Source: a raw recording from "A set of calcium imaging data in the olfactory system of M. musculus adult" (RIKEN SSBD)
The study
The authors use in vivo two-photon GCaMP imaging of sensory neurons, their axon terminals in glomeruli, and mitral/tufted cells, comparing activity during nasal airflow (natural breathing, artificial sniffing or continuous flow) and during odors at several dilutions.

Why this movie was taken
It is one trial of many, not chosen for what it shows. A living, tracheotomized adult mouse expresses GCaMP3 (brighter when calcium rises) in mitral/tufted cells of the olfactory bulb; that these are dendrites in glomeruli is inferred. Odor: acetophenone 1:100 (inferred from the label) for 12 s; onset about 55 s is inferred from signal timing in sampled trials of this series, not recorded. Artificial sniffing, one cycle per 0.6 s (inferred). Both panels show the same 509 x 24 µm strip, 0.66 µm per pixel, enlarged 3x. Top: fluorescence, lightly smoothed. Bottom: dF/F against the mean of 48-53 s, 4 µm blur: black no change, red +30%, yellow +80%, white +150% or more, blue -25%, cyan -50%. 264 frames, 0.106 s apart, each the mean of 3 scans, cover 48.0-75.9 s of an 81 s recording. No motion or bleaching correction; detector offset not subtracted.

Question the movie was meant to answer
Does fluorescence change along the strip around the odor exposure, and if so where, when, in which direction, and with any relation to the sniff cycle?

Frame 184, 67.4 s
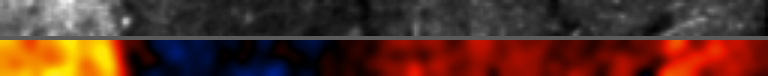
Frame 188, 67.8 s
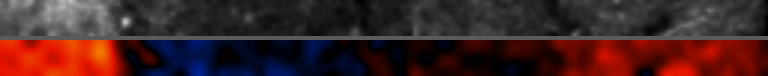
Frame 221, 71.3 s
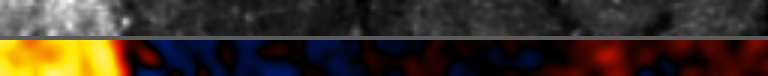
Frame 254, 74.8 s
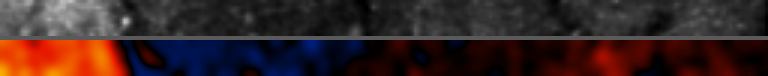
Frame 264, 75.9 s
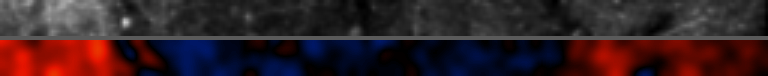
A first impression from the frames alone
One glomerular domain keeps bursting with the sniff cycle for about 8 s after odor drive ends, while its in-phase partner is silent. Seen: bright-end tufts return to about 65-80% above baseline from 68.4 s, pulse every 0.6 s and fade to 24-48% by 75-76 s. The stretch between the gaps, which pulsed in step during odor, stays near or slightly below baseline. Before odor the bright end swung only about 2%; it now swings about 13%. The notes report the same pattern in all four trials. Inference: lingering odorant on a high-affinity receptor is simplest. A lasting odor-induced gain in airflow sensitivity, in axons or tufts, would be more novel and is not excluded.

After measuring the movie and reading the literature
One odor-driven bulb region pulses after odor ends
In 4 of 4 trials from one mouse, after a 12-second odor ended, one patch of the olfactory bulb had one weakened pulse and then went on pulsing with every sniff for at least 7 seconds, while a partner patch that had pulsed with it fell back to its faint pre-odor rhythm; the cause is untested, with odor left in the nose the likeliest.

Tests of cause could not be run: there is no odor or airflow trace, blank valve trial, flow stop or sensory-terminal imaging. What follows separates what is seen from what is inferred.

Seen. The strip crosses several domains, probably glomeruli (inferred). The bright end (A) and the stretch between the gaps (C) pulse with every 0.6 s sniff during odor. In 4 of 4 trials, all from one field in one mouse, A goes on pulsing after odor and C does not. In the main movie A falls for about 0.9 s after its last odor peak, to a fifth above baseline, then pulses return, grow over two or three sniffs to about 80% and fade to 44% by 75.6 s. The dip holds one weakened pulse, a shoulder seen in C too in three of four trials. C returns to its pre-odor mean and faint ripple, so it is at baseline rather than silent. In trial 4 stimulus and after-bursts are late together. Domain B is flat at the sniff frequency, in-plane image shift is under 0.1 pixel and off-frequency controls are four times smaller; averaging and clipping cannot create the rhythm. The excerpt ends before A reaches baseline.

A's pulses also lag their odor-period timing by 46-69 ms after odor, against 113-132 ms before odor, in 4 of 4 trials and both panels.

Inferred. I think weak odor drive remains: acetophenone left in the nose or tubing, sniffed over a sensitive receptor, with adaptation or inhibition making the dip. A study using artificial inhalation gives incomplete clearance as the likely reason for small post-odor transients (PMC6597857). I put this at about 0.62. Evidence against it: the response is not monotonic, the lag stays steady while the mean falls by about 30-45%, post-odor amplitude in the gray panel at first equals that during odor, and decay fits are inconsistent.

A lasting gain in airflow sensitivity (0.1) should be greatest at once, but a dip intervenes, timing stops about halfway and C shows no gain. A flow or valve effect, known in lateral glomeruli, would explain the shoulder shared by A and C and is raised to about 0.13; a bulb afterimage is similar.

What is left as new beyond PMC6597857 is a train of at least 7 s in one of two domains that pulsed together, with a dip and a timing shift. It is seen in one field; its generality is unknown. The source paper could not be opened, so it may already plot this.

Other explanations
1. Bulb-intrinsic afterimage or persistent M/T excitability: about 0.13. For: one domain, seconds-long; such works exist by title (Matsumoto 2009, Patterson 2013, seen only as references). Against: deep modulation at each sniff implies ongoing peripheral drive, and a dip precedes it.

2. Lasting odor-induced gain in airflow sensitivity: about 0.1. For: timing shifts toward A's pre-odor airflow timing and the new lag is steady while the mean falls. Against: gain should be greatest at once, yet a dip intervenes; timing stops about halfway; C, also airflow-locked, returns to its pre-odor amplitude.

3. Valve or airflow change at offset acting on a mechanosensitive glomerulus: about 0.13. For: glomeruli responding to vacuum return are published (PMC6768483), and a flow transient would explain the dip and the shoulder shared by A and C. Against: the published effect is in lateral and not dorsal bulb, and C's ripple does not grow. A blank trial is needed.

4. Motion, bleaching, saturation, projection or GCaMP decay: about 0.02.

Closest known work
Nearest opened: PMC6597857. Anesthetized mouse, artificial inhalation, two-photon imaging of M/T and other cells; small inhalation-linked transients right after odor are attributed to incomplete clearance. Same: sniff-locked response after odor. Left as new here: a train of at least 7 s in one of two domains that pulsed together, preceded by a dip, with a reproducible 46-69 ms timing shift.

PMC6768483 (opened): glomeruli responding after odor when vacuum returns, traced to pressure; differs: lateral-bulb input, mainly at low concentration.

PMC8059884 (opened): glutamate on M/T dendrites can return slowly after offset; sniff coupling falls with concentration; sorption or clearance offered to explain differences between odorants. Differs: glutamate reporter, no dip and rebound in the passages read.

PMC6397952 (opened): M/T cells sensitive to concentration decrements, adaptation proposed. Differs: spikes, controlled steps.

PMC3578271 (opened): OFF responses in 2% of glomerular regions, 3% of juxtaglomerular cells. Differs: transient OFF responses.

PMC11908152 (opened): non-monotonic M/T glomeruli through inhibition. PMC9352350 (opened) and PMC5890244 (opened): acetophenone-sensitive glomeruli. No post-odor result in the passages read.

PMC3610170 and PMC4672005 (opened): apparent offset responses from sniff bursts in awake mice; concentration and adaptation. Not the same effect.

PMC3761593 (Patterson 2013): not in the open collection, not read.

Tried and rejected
Could processing produce it? Averaging three scans (0.106 s) gives 5.7 frames per cycle, which blurs pulse shape but cannot create the 0.6 s rhythm in A and not in B. Display clipping: colour-panel A pixels at white are 0.02-0.7% during odor and 0 in 69.2-76 s; gray clipping is about 0.5% and at most 0.09%. My first "negligible" count covered only the main movie; over 69-75 s the others have 46 (_2), 62 (_4) and 20 (_5) clipped gray pixels in the whole strip, against 2. dF/F is decoded from display colours, and the two panels differ in scale, so only relative sizes are firm. The clip stops at 75.9 of 81 s, so the end of the bursts is not seen.

Also rejected: motion (in-plane registration; z motion only indirectly, by flat B), duplicate frames, chance rhythm, recording-clock artefact (_4 shifts with its stimulus), GCaMP decay alone (new rises in A), mis-set sniff period. Dropped: "missed pulse" as a strict statement (shoulder), any clearance constant, C as a phase clock. The bright dot by A pulses weakly, probably blur, and was not used.

